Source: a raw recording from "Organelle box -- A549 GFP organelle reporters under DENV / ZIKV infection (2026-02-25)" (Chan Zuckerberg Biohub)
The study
Live A549 human lung adenocarcinoma cells, each well carrying one GFP-tagged organelle marker (EDC4, MAP1LC3B, NCLN, ATP1B3 or GOLGA2), were imaged in 3D every 6 h on a spinning-disk confocal in four conditions: two uninfected wells, one Dengue-infected and one Zika-infected.

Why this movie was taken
It is one of nine fields of the Zika well D4 with the ATP1B3 marker, part of a collection for comparing organelle reporters and cell appearance with and without virus. Comparison fields are Dengue well C4 (9) and uninfected wells A4 and B4 (17). Nobody chose it for what it shows. Left panel: GFP-tagged ATP1B3, a plasma membrane marker, as a maximum projection that may not span the whole cell depth, gamma 0.7; the brightest parts can saturate. Right panel: label-free phase reconstructed from brightfield, one plane. 0.352 µm per pixel in both. Only 4 frames, at 0, 6, 12 and 18 h after the first; filming began a few hours after virus was added, dose not given. No channel reports which cells are infected. Cells can move, divide or detach unseen between frames. Contrast is fixed; bleaching, drift and focus are not corrected. Fields of one well may overlap and are not independent replicates.

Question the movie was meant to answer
In a well given Zika virus, do the ATP1B3-GFP signal and the cells' number, shape and phase appearance change over 18 h, and if so how, compared with uninfected wells?

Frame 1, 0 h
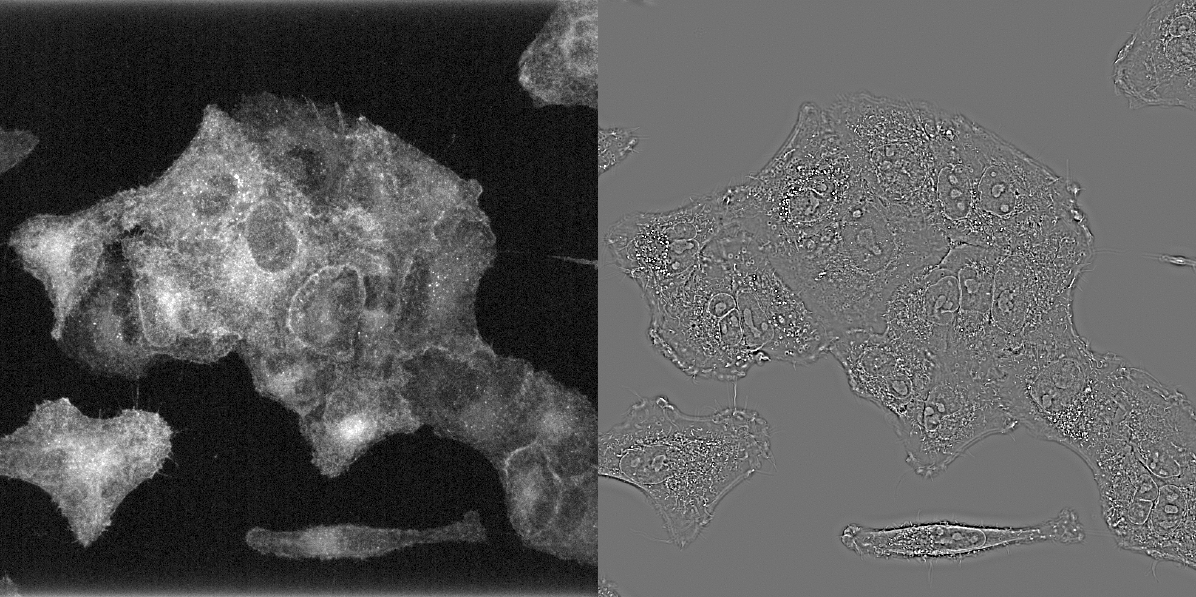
These A549 lung carcinoma cells carry GFP on ATP1B3, the β3 subunit of the Na⁺/K⁺-ATPase. In other work, β subunits help the catalytic α subunit fold and leave the ER. The assembled pump then exports three Na⁺ for every two K⁺ imported, sustaining the ion gradients behind cell volume and membrane potential. The reporter therefore follows plasma membrane plus pump in transit, but not pump activity. Zika virus enters by endocytosis and replicates on remodelled ER, so infection could disturb pump delivery, cell shape or adhesion; the experiment asks whether any of this appears over 18 h.

For now the cells look healthy and well attached. Most form one cohesive epithelial-like island, with a few separate neighbours, including a spindle-shaped one. ATP1B3 covers their surfaces and marks cell borders and fine filopodia, while nuclei stay darker. Brighter areas beside some nuclei may be pump in the secretory pathway or simply thicker cell body in the projection, and scattered puncta are probably endosomes or other carriers. Brightness differs between neighbours, probably through expression or thickness. Phase shows smooth-edged nuclei with distinct nucleoli and granular cytoplasm, without widespread rounding, blebbing or large vacuoles. This does not exclude early infection, and no marker says which cells carry virus.

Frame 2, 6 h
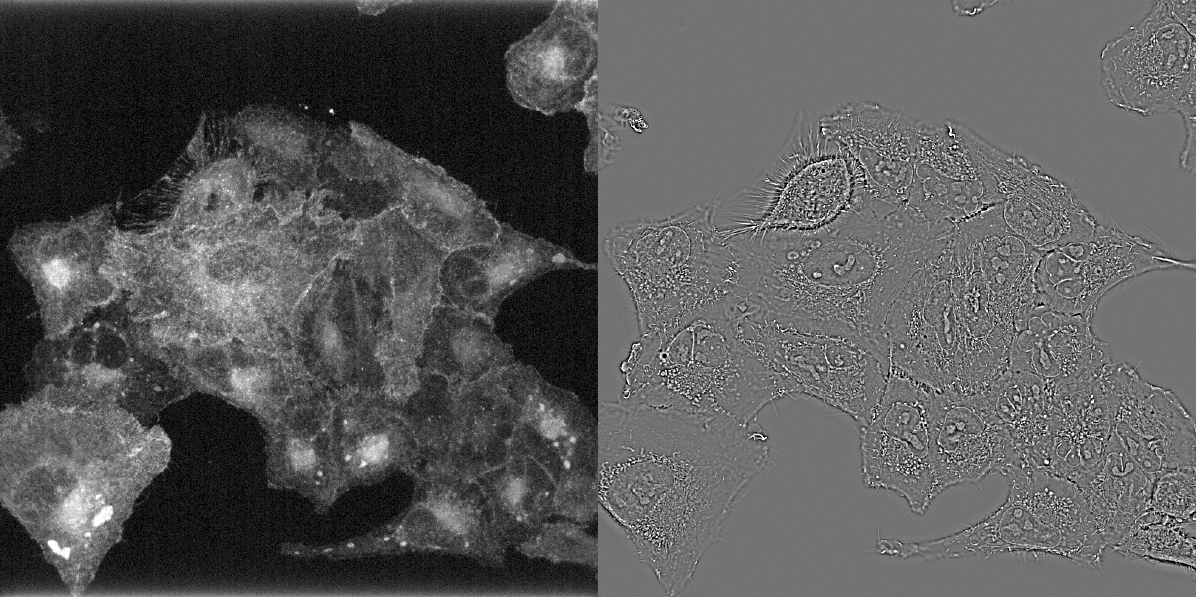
The cells are losing ATP1B3 from their surfaces while keeping or concentrating it beside the nucleus. Typical signal over the cells has fallen by about a fifth since 0 h, yet many now hold a compact juxtanuclear mass, clearer than the earlier diffuse brightening. In one cell at the island's tip the surface lost about two-thirds of its signal while its mass stayed as bright. The masses are probably pump held in the ER-Golgi region. Several cells carry bright bodies, saturated in the lower cell that now meets the island, perhaps endosomes or lysosomes. In other work flaviviruses repress host translation (PMC5225315), and stressed alveolar cells retain the pump's β subunit in the ER and lose it from the surface (PMC7073107); faster internalisation would also fit. Three uninfected fields filmed alike do not dim by 6 h and show few such masses, so bleaching is an unlikely cause. Borders are still labelled, so delivery has not simply failed.

At the island's free edge one cell has pulled in, leaving a fan of ATP1B3-positive retraction fibres still anchored to its former footprint. Phase shows it compact and granular, without a clear nucleus, which fits mitotic rounding or early detachment. Elsewhere cells have spread and closed gaps, and most nuclei keep distinct nucleoli, so widespread cell damage is not evident.

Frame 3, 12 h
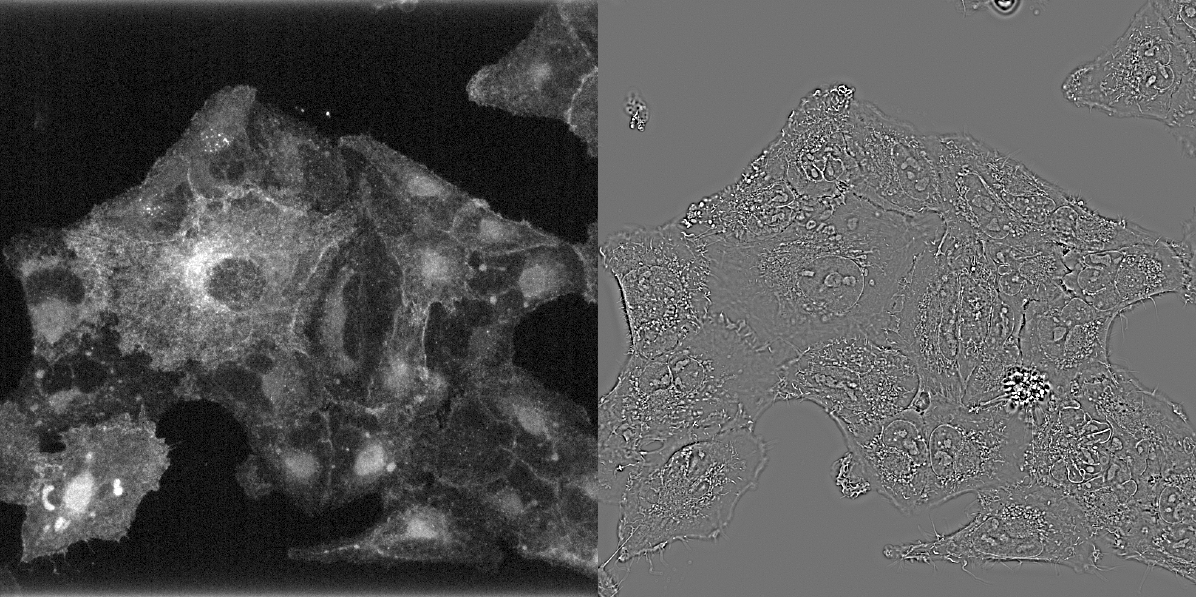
The cell that had pulled in at the island's edge appears to have divided, making mitotic rounding likelier than detachment. Two neighbouring cells, separated by an ATP1B3-lined border, now fill its footprint, and the retraction fibres have gone. In other work such fibres preserve a memory of the interphase shape (PMC7614879), which would fit the daughters respreading here. Each cell has a similar cluster of bright puncta near its nucleus, perhaps inherited endosomes or Golgi fragments, although division itself fell between frames.

Surface ATP1B3 keeps falling across the island, to about 40% below its starting level over typical cell area. The large central cell is an exception: since 6 h its surface has held steady while it gathered a bright crescent beside the nucleus. Zika can gather remodelled ER on one side of the nucleus in other work, but ordinary Golgi or endosomal traffic could also explain this. The rounded, vacuole-like bodies that phase shows near this cell's margin were already there earlier and lie outside the crescent, so they do not mark a new response. The internal pool is not growing everywhere: the mass in the cell at the island's tip has lost over half its brightness and become more diffuse, while the lower cell keeps large bright bodies, some now curved or paired.

A compact, coarse granular body on the island carries little ATP1B3 and is probably a dying cell or debris. Most cells remain spread with distinct nucleoli, so damage is still limited.

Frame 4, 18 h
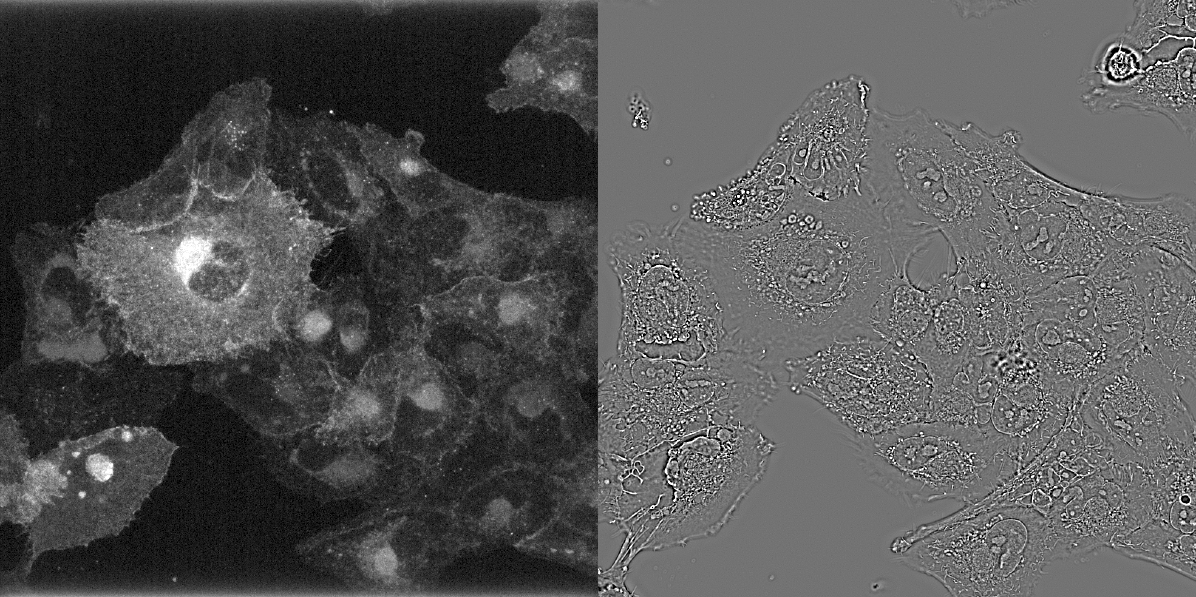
The large central cell has condensed its ATP1B3 crescent into a compact, near-saturated mass beside the nucleus, while its surface signal holds. In other work, Zika replication vesicles and remodelled ER cluster on one side of the nucleus in A549 cells (PMC13288479), so pump may be held up in an altered secretory system here. A swollen Golgi or late endosomal pool would look similar, and this marker cannot separate them. Phase still shows a smooth, oval nuclear outline, so the mass probably lies over the nucleus rather than indenting it.

Most neighbours have lost surface ATP1B3: signal over typical cell area is about 60% below its starting level, though many keep small juxtanuclear masses. The lower cell has lost its curved bodies but keeps one large mass and several small ones, so this pool remodels rather than simply accumulates.

Phase now shows large, smooth, sharp-edged compartments in the lower cell and in the cell at the island's tip, where one about 24 µm wide is filled by the reporter. Zika causes ER-derived vacuoles in other work (PMC6971992), but their origin here is unknown.

Beside the central cell, two compact cells with matching masses border a new gap crossed by fine fibres. Two elongated nuclei already lay side by side there at 12 h, so two neighbours have probably pulled in, without a division being needed. Cells have filled the island's bay, while one cell in the separate cluster has rounded, through mitosis or death. Over 18 h there is no widespread cell loss.

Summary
ATP1B3 helps the Na⁺/K⁺-ATPase fold, leave the ER and reach the plasma membrane, so the GFP reporter shows surface pump plus pump in transit, not pump activity. At 0 h the A549 cells were spread in a cohesive island, with ATP1B3 mostly on surfaces, borders and fine protrusions. Surface signal then fell steadily: typical signal over the cells was about 20, 40 and 60% below its start at 6, 12 and 18 h. From 6 h many cells held a compact mass beside the nucleus, and the lower cell contained large, very bright bodies. The large central cell kept its surface signal after 6 h, gathering a crescent at 12 h and a near-saturated juxtanuclear mass at 18 h. Meanwhile the cells migrated and closed gaps. An edge cell rounded over retraction fibres at 6 h and had probably divided by 12 h. By 18 h two neighbours had pulled in beside the central cell, and smooth, sharp-edged compartments had appeared in several cells. A few bodies looked dying or rounded, but most cells stayed attached.

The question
Yes for ATP1B3, less clearly for the rest. Total reporter signal in this field fell about 30% while it rose 32–38% in three fields from the two uninfected wells, so bleaching shared by all wells cannot explain the loss. A second field of the same Zika well fell about 35%, with compact masses of the same kind; automated counts of compact bright spots rose from 3–6 to 13–21 per field in the Zika well but stayed at 3–9 in uninfected fields. A Dengue field also dimmed, mainly between 12 and 18 h, and gained some masses, so the response is not unique to Zika. Cells covered 54% of this field at 0 h and 69% at 18 h, against rises to 77–93% in uninfected fields from 55–66%; slower spread or growth is possible, but starting density and migration prevent a firm claim. No net loss was evident. Shapes changed through spreading, rounding and probable division, as in the controls. In phase, large sharp-edged compartments at 18 h appeared in both Zika fields and were not seen in the three uninfected ones. This is an association with one Zika well: infected cells are unmarked, the two Zika fields are not independent, and a well difference remains possible.

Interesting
1. Cells in the Zika well lose surface pump while juxtanuclear masses persist. Flaviviruses repress host translation (PMC5225315), and in stressed alveolar cells ER retention of the β subunit lowers surface pump (PMC7073107); less synthesis, blocked export or faster internalisation and degradation could each act here. The decline is firm, its cause is not. Surface-only antibody labelling, a pulse-chase of the tagged protein and virus staining of the same cells would separate these.

2. The central cell keeps its surface bright from 6 h while concentrating ATP1B3 beside the nucleus (12–18 h). In A549 cells Zika replication vesicles and modified ER cluster on one side of the nucleus (PMC13288479), so pump may be trapped there, or in Golgi or recycling endosomes. The accumulation is clear; nuclear indentation is not, because phase shows an oval outline. Staining for Zika NS3 or dsRNA with ER, Golgi and endosome markers would test this.

3. Late bodies and compartments differ between cells. The lower cell's bright bodies go from irregular or curved (6–12 h) to mainly round (18 h), perhaps maturing lysosomes or aggregated reporter. Separately, the cell at the island's tip gains a smooth compartment about 24 µm wide filled with reporter at 18 h, possibly dilated ER, since Zika causes ER-derived vacuoles in other work (PMC6971992). Remodelling is fairly certain, identity is not. Faster imaging with LAMP1 and ER markers would help.

